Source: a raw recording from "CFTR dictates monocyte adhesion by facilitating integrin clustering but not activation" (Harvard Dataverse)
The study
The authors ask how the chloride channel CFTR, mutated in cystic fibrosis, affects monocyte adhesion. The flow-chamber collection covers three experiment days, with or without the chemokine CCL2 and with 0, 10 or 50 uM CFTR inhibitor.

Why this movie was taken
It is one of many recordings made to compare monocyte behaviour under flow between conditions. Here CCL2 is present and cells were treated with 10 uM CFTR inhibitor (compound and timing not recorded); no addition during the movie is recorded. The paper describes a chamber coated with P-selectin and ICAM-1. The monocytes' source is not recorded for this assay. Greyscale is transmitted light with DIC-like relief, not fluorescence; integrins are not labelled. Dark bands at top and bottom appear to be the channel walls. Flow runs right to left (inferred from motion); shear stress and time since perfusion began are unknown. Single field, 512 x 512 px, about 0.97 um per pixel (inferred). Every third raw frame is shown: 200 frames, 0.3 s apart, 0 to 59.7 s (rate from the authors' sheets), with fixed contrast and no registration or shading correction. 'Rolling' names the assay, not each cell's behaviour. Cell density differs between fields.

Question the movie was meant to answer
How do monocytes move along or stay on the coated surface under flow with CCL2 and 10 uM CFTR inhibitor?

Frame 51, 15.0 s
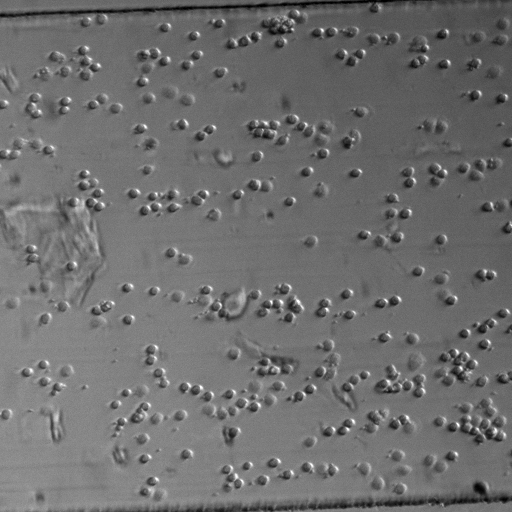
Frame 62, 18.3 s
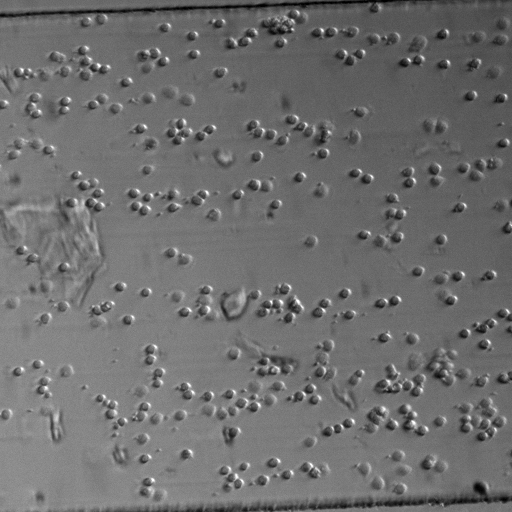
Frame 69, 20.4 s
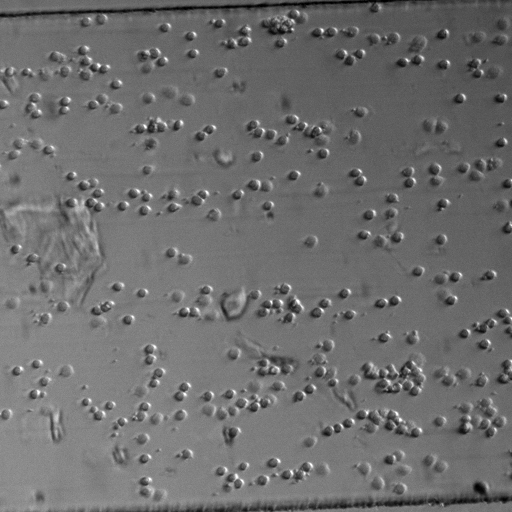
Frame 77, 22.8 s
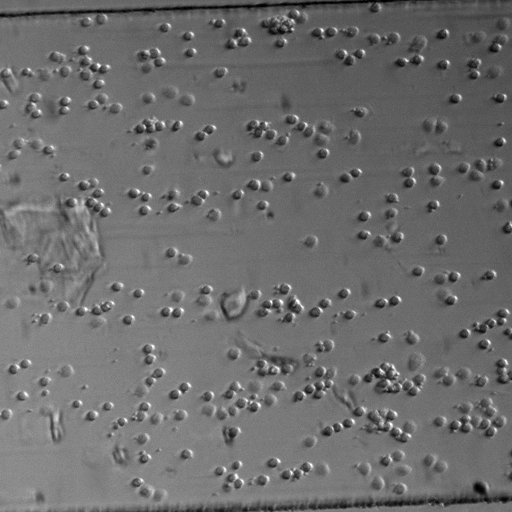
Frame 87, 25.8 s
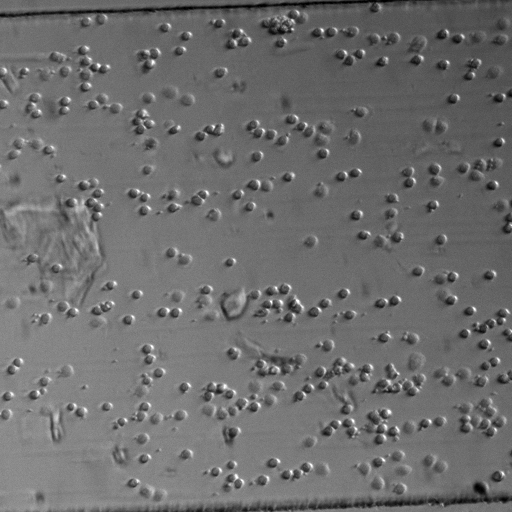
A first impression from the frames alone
One roller visits two held cells and then stops on open coating. Seen: the cell rolls up to a pale cell by about 16.8 s, creeps beside it for about 9 s, rides over it at about 27-29 s, moves quickly to the next held cell by about 30.6-31 s, slides round its flank, rolls on at about 3 µm/s and stops near 40 s, shifting hardly at all to 59.7 s. It fails to stay at either neighbour yet holds without one, and the stop looks abrupt, not a long deceleration. Inference: slow passage and repeated delays may give it enough time with CCL2 to switch integrins on, about 25 s after first contact. A sticky spot is the main alternative.

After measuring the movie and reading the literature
Monocyte passes held cells, then stops alone
One white blood cell rolled slowly past two stationary cells and then stopped on open coating about 25 seconds after it appeared; it is one of 16 such open-coating stops in this movie, and whether its earlier delays caused the stop cannot be told.

A monocyte rolling on P-selectin and ICAM-1 with CCL2 may keep rolling or arrest. The first reader followed one cell past two held neighbours to a stop and suggested that the delays had primed it.

The missing evidence comes first. Integrins are unlabelled, so activation is unseen. No other tracked cell visited the stop point, so a sticky spot is untested. The population test of contact time is too weak: stopping after 12 s on the surface compared with 6-12 s has a rate ratio of 1.31 (0.40-4.58), and 1.14 (0.46-2.9) for at least 3 s beside neighbours compared with less.

The event itself is real, for one cell. One unbroken track covers frames 51-200. The cell appears beside a third held cell, creeps at 0.6-1.3 µm/s beside the pale cell, rides over it, jumps at about 12 µm/s, swings round the strand cell, rolls freely at about 4 µm/s for only about 3 s, brakes near 40 s, creeps until about 49 s and is then immobile.

Such stops are not special here. My first count was inflated by tracker jumps onto pale cells (about 7 of 12 viewed) and is withdrawn. After rejecting already occupied sites, 37 first stops remain in this movie, 16 with no neighbour within 13 µm. Across fields there are 158 stops per 4,031 rolling cell-seconds with CCL2 (three fields) and 42 per 19,361 without (two fields). This fits chemokine-dependent arrest, but inhibitor dose and density differ too. Against a simple reading, stops were commoner near neighbours in 4 of 5 fields, so neighbours may help locally, or residual swaps remain.

Rollers are slower beside held cells in 4 of 4 fields measured, with or without CCL2. Blocking by an obstacle is the likely cause (inference).

A small knob on the cell passes from rear to front as it rolls and points downstream as braking begins. It probably marks rotation; a sling or chock is speculation.

Could the data handling make this? There is no projection, averaging or registration. Only every third raw frame is shown, so steps under 0.3 s, such as the release from the pale cell, are unseen; the later standstill of about 10 s cannot come from that.

The nearest work opened is a review of selectin rolling followed by chemokine-triggered arrest; the remaining novelty is one itinerary. P-selectin can activate integrins within sub-seconds locally and about a minute globally, so the literature does not settle a 25 s delay. The source paper could not be opened.

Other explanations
1. Accumulated contact time switches integrins on (first reader). About 15%. For: order of events, CCL2 present. Test: stopping rate after more than 12 s on the surface vs 6-12 s, ratio 1.31 (95% interval 0.40-4.58; 8 and 6 stops); with at least 3 s beside neighbours vs less, 1.14 (0.46-2.9; 13 and 10 stops) (three CCL2 fields). No rise detected, but a several-fold rise is not excluded. Before filtering, some thresholds gave ratios up to 1.89 and 1.69, all intervals spanning 1. In unfiltered field 2, cells with no prior neighbour time had 0 stops in 17 cell-s against 7/41, 14/103 and 7/70, the direction the idea predicts from zero but not with growing time.
2. Sticky spot. About 10%. No other tracked cell came within 9 px of the stop point in 60 s: untested.
3. A knob on the cell swings to the front and anchors or chocks it. About 5%. Seen: feature at the rear at frames 112-125, on top at 127-130, projecting at the leading edge from 132 as braking begins. One cell; small bodies are common; may only mark rotation.
4. Tracking swap for this cell: excluded at the 0.3 s sampling by track continuity and by eye.

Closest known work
Nearest: PMC3392659 (opened in passages), review: after selectin rolling, chemokine signalling raises integrin affinity and causes arrest. Same process, neutrophils, no held-cell encounters. What is left as new is only this one cell's itinerary.
PMC9692129 (passages): P-selectin activates β2 integrin locally within sub-seconds and over the cell within about a minute; the global timescale is compatible with the 25 s idea, the local one is faster. Neutrophils.
PMC3656870 (passages): immobilised MCP-1 (CCL2) raises THP-1 adhesion to VCAM-1 within 100 ms; AFM.
PMC3281875 (passages): adherent cells alter drag and shear beside them; tumour cells caught downstream of neutrophils.
PMC4928115 (passages): tether breakage gives a forward jump, about 15% become slings; neutrophils at high shear.
PMC13685610 (passages): same group, chemokine-induced rolling-to-adhesion transition and integrin clustering.
PMC11760921 (source): not accessible.

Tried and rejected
My own first arrest counts are withdrawn. Of 83 raw stops in this movie, an eye check of 12 open ones showed about 7 were the tracker jumping onto a pale cell or debris. The occupied-site filter then removed 30 of 80 first stops as swaps and 13 as too early to test, leaving 37; of these the 16 open ones, viewed, look like a roller arriving and halting, one (frame 28, near (288,475)) without its approach being tracked.
Withdrawn because they used raw stops: abruptness percentiles and '9 of 28 multi-contact rollers later arrest'.
Shuffled montage for front knobs: unscorable. Adaptive local tracker: swapped.

